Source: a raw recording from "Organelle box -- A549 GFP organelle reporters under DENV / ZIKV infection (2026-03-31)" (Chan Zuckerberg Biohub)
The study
Live A549 human lung adenocarcinoma cells, each well carrying one GFP-tagged organelle marker, are imaged every 6 h on a spinning-disk confocal with dengue virus, Zika virus or no virus (two control wells).

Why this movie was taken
It is one of 9 fields from the dengue well (C2) with the TOMM20 marker, part of a systematic collection of organelles under infection; it was not chosen for what it shows. Left panel: GFP-TOMM20, marking the mitochondrial outer membrane, as a maximum projection that may not span the cells' whole depth. Right panel: label-free phase of the same field, one plane. Four frames, at 0, 6, 12 and 18 h after the first; filming began a few hours after virus was added (exact delay and dose not given). 0.352 µm per pixel. Fluorescence has gamma 0.7 and fixed contrast; the brightest parts can saturate. No correction for bleaching, drift or focus was added. No channel reports which cells are infected. Cells can move, divide or detach unseen between frames. Fields of one well may overlap and are not independent replicates.

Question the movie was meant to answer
Do the distribution, shape or brightness of mitochondria, and the cells' appearance in phase, change over 18 h in a dengue-exposed well, and how does this compare with uninfected and Zika wells?

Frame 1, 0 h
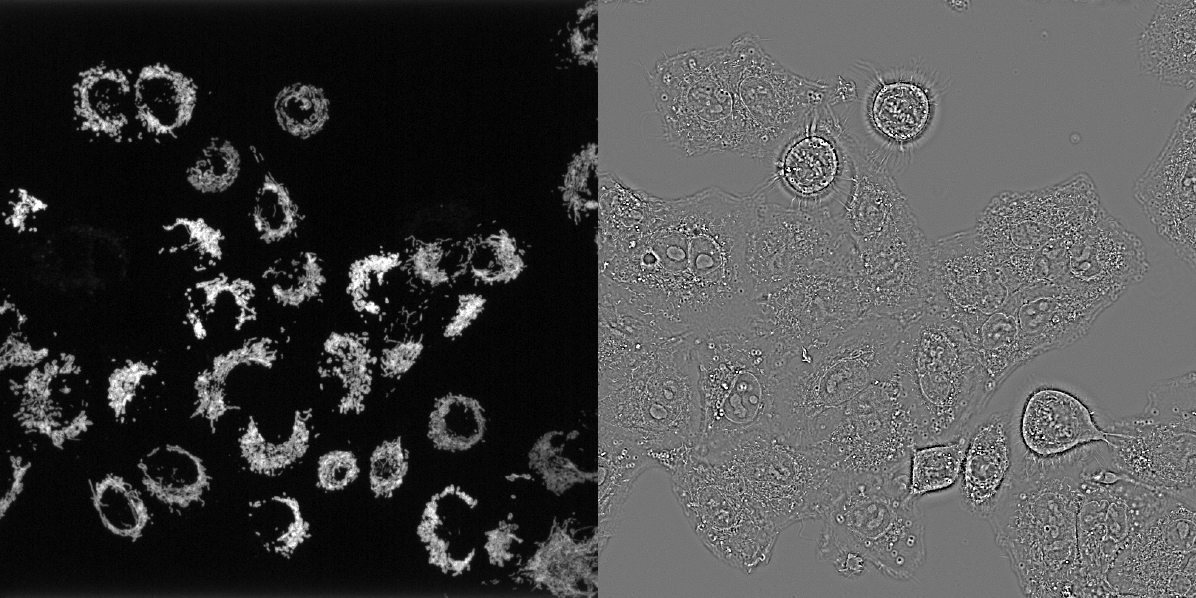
A549 cells are lung epithelial cells that grow as flat, adherent islands. Their mitochondria form a network that fusion (mitofusins, OPA1) and fission (DRP1) continually reshape, while microtubule motors position it. TOMM20, a receptor of the outer-membrane protein import complex, outlines these organelles. Dengue replicates on remodelled ER, which contacts mitochondria. In other work it has been reported both to elongate them, through NS4B and reduced DRP1 activity, and to fragment them, through protease cleavage of mitofusins. The experiment asks which change, if any, emerges here.

At this first time point, already hours after virus addition, most cells are spread and joined in islands, with clear nuclei and nucleoli. Their mitochondria gather around the nucleus as rings or one-sided crescents, leaving the thin periphery sparse. Shapes already differ between neighbours: some cells hold short rods and grains, others longer tubules. TOMM20 brightness varies too, and one binucleate cell is almost dark, probably reflecting uneven reporter expression. Two round cells held by radiating retraction fibres are probably entering mitosis, though detachment is possible; a few others are compact and less spread. None of this can be attributed to dengue, since infected cells are unmarked and this variety may be the culture's normal baseline.

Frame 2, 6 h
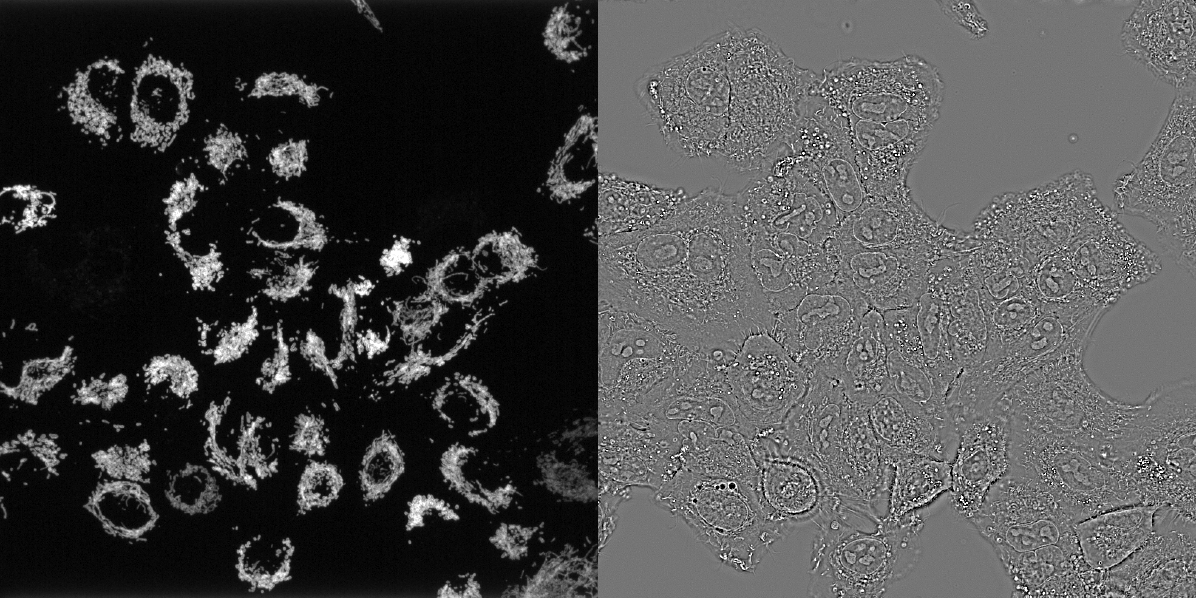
The culture is still growing and spreading, and cells now cover about 71% of the field, up from about 64%. Both round cells held by retraction fibres are gone, and flat cells with clear nuclei, some in close pairs, occupy that part of the island. This fits the earlier mitosis reading, with daughters re-spreading, although 6 h gaps hide the divisions and detachment of either cell remains possible. Their TOMM20 reads brighter than in the round cells, probably because rounding lifts mitochondria out of the projected depth. The compact teardrop-shaped cell, which held one mitochondrial ring, has given way to two flat cells, each with its own nucleus and crescent, so it probably divided too. Another cell has newly rounded, with a dim ring of mitochondria.

Mitochondria remain gathered around or beside nuclei, but many crescents have been repositioned or narrowed as cells moved and packed together in the island's middle. Longer tubules are still present in several cells of the right-hand island, while neighbours keep short rods and grains, so TOMM20 shows neither uniform elongation nor fragmentation. Local fusion and fission balance, or cell shape, could explain this; a dengue effect is not distinguishable. The nearly dark binucleate cell persists, supporting low reporter expression rather than cell loss.

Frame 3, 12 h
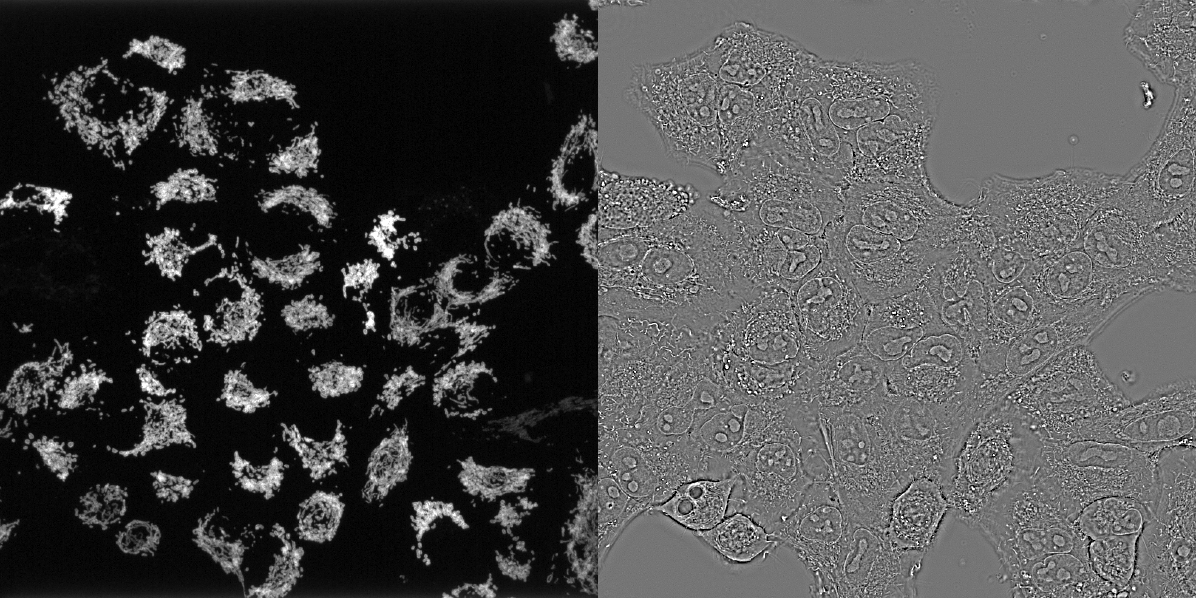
The island keeps growing and rearranging, and its right-hand lobe has joined the neighbouring cells across what was a gap. The cell that had newly rounded at 6 h has gone, and two compact cells with similarly dim TOMM20 now lie side by side near its position. They may be its daughters, with the division unseen. They could instead be that cell and its flat neighbour, now contracted: the neighbour's ring of long tubules has no clear match now, and one compact cell holds two large round inclusions where the neighbour had dark droplets. Their dimness is expected of rounded cells and need not mean weak expression. Near the lower right, a wedge-shaped cell has been replaced by two compact cells with smaller TOMM20 clusters, probably a division. Two other cells near the lower edge have stayed compact since the first frame, 12 h in all, far longer than mitosis normally lasts. Their mitochondria, previously rings, now also overlie the nucleus in projection, perhaps because the cells have thickened.

In the crowded middle, narrow bundles have become broader patches and crescents, as expected when cells flatten and mitochondria are repositioned along microtubules. Many of these cells hold short rods and grains, while long tubules persist in the right-hand group. Fission may have gained locally, but motion and unmarked infection prevent attributing this to dengue. Phase shows spread cells with intact nuclei and no widespread cytopathic effect.

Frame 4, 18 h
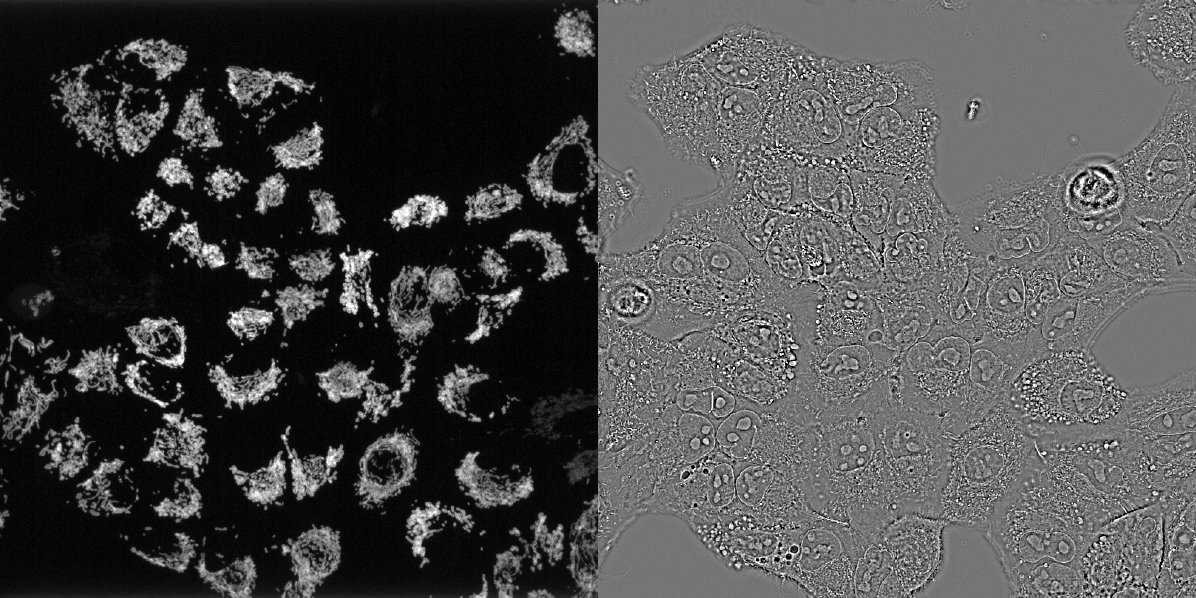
The epithelial island keeps packing cells: its upper middle holds about nine TOMM20 clusters where there were about five, each roughly half to two-thirds the earlier size, beside smaller, closely set nuclei. Unseen divisions plus migration probably explain this. The two compact, dim cells that lay side by side at 12 h are gone; flat cells with clear nuclei and one vesicle-rich cell occupy that place, so they probably re-spread, though loss and replacement cannot be excluded. Of the two cells compact since the start, one has flattened while the other is still raised. Two cells have newly rounded. The smaller, about 13 µm across against 20 µm for the round cells at 0 h, has clumped TOMM20 over a diffuse haze and no retraction fibres; it is more probably dying or detached than mitotic. The larger could be either, since the mitochondria beneath it may belong to a neighbour.

Mitochondria follow cell shape again. In the cell that flattened, a dense, elongated network has opened into a ring around the nucleus while keeping its long tubules. Short rods and grains still dominate many neighbours, so no population-wide shift towards fission or fusion appears. A few cells look richer in vesicles or droplets, possibly lipid or vacuoles; one beside the right-hand gap has filled with them since 12 h. Most cells stay spread with intact nuclei. A dengue effect would need the control and Zika wells to judge.

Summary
A549 cells grow as a flat, dividing epithelial sheet, and their mitochondria are shaped by fusion and fission and positioned along the cytoskeleton. At 0 h, TOMM20 marks rings and one-sided crescents around nuclei, with short rods in some cells and tubules in others. Two cells are rounded on retraction fibres. By 6 h, flat cells, some paired, occupy their place, and two flat cells replace a teardrop-shaped one. At 12 h, two compact, dim-TOMM20 cells lie near where another cell had rounded at 6 h; they may be its daughters, or that cell and a contracted neighbour. By 18 h, flat cells fill that area, nuclei are crowded in the upper middle and two more cells are round, the smaller probably dying. Cells cover about 64% of the field at first and 75% from 12 h, so growth and migration continue, although every division is inferred across a 6 h gap. Mitochondria rearrange as cells pack or spread, while rods and tubules coexist at every time point. Most cells keep intact nuclei and attachment.

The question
This movie answers partly. Mitochondrial distribution changes from 0 to 18 h, with about five clusters becoming nine smaller ones in the upper middle between 12 and 18 h, but this follows cell packing. No population-wide elongation, fragmentation or collapse appears by eye. Average TOMM20 brightness within mitochondria stays level; only the saturated fraction is smaller at 18 h, and a slight dip also occurs in an uninfected field, so protein loss is not shown. Two uninfected fields and one Zika field show similar spreading, crowding, mixed mitochondrial shapes and level TOMM20. Phase is the one possible difference: bright granules per cell area rise by about half here and by less in two other dengue fields, but stay flat in those uninfected and Zika fields. The dengue values at 18 h are no higher than one control holds throughout, each condition is represented by one well (two for controls), and focus affects the count. This is a lead, not a dengue effect. Infected cells are unmarked and may be few, so the movie cannot show that dengue does nothing either.

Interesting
1. A few cells hold many vesicles or droplets at 18 h, including one beside the right-hand gap that was much plainer at 12 h and one at the lower edge with large inclusions. They could be lipid droplets, vacuoles or surfactant-related bodies, from infection, stress or crowding; control cells can be granular too. Dengue raised droplet number in BHK cells [PMC2760139], but lowered it in other permissive cells [PMC11051834]. The appearance is clear, the identity uncertain. Lipid, lysosome and dengue NS3 or dsRNA staining, with counts across all wells, would test this.

2. A binucleate cell stays nearly dark in TOMM20 from 0 to 18 h beside bright neighbours. A faint perinuclear signal persists and the cell stays spread, so low reporter expression is likelier than loss of mitochondria; I am fairly confident. A membrane-potential dye plus antibody against endogenous TOMM20 would separate these.

3. Long tubules recur in the right-hand group while neighbours hold rods. This could be inherited mitochondrial state, local cell shape or different infection status. The contrast is visible, its cause a guess. Lineage tracking at 10-minute intervals, followed by viral staining and DRP1 measurement, would distinguish them.

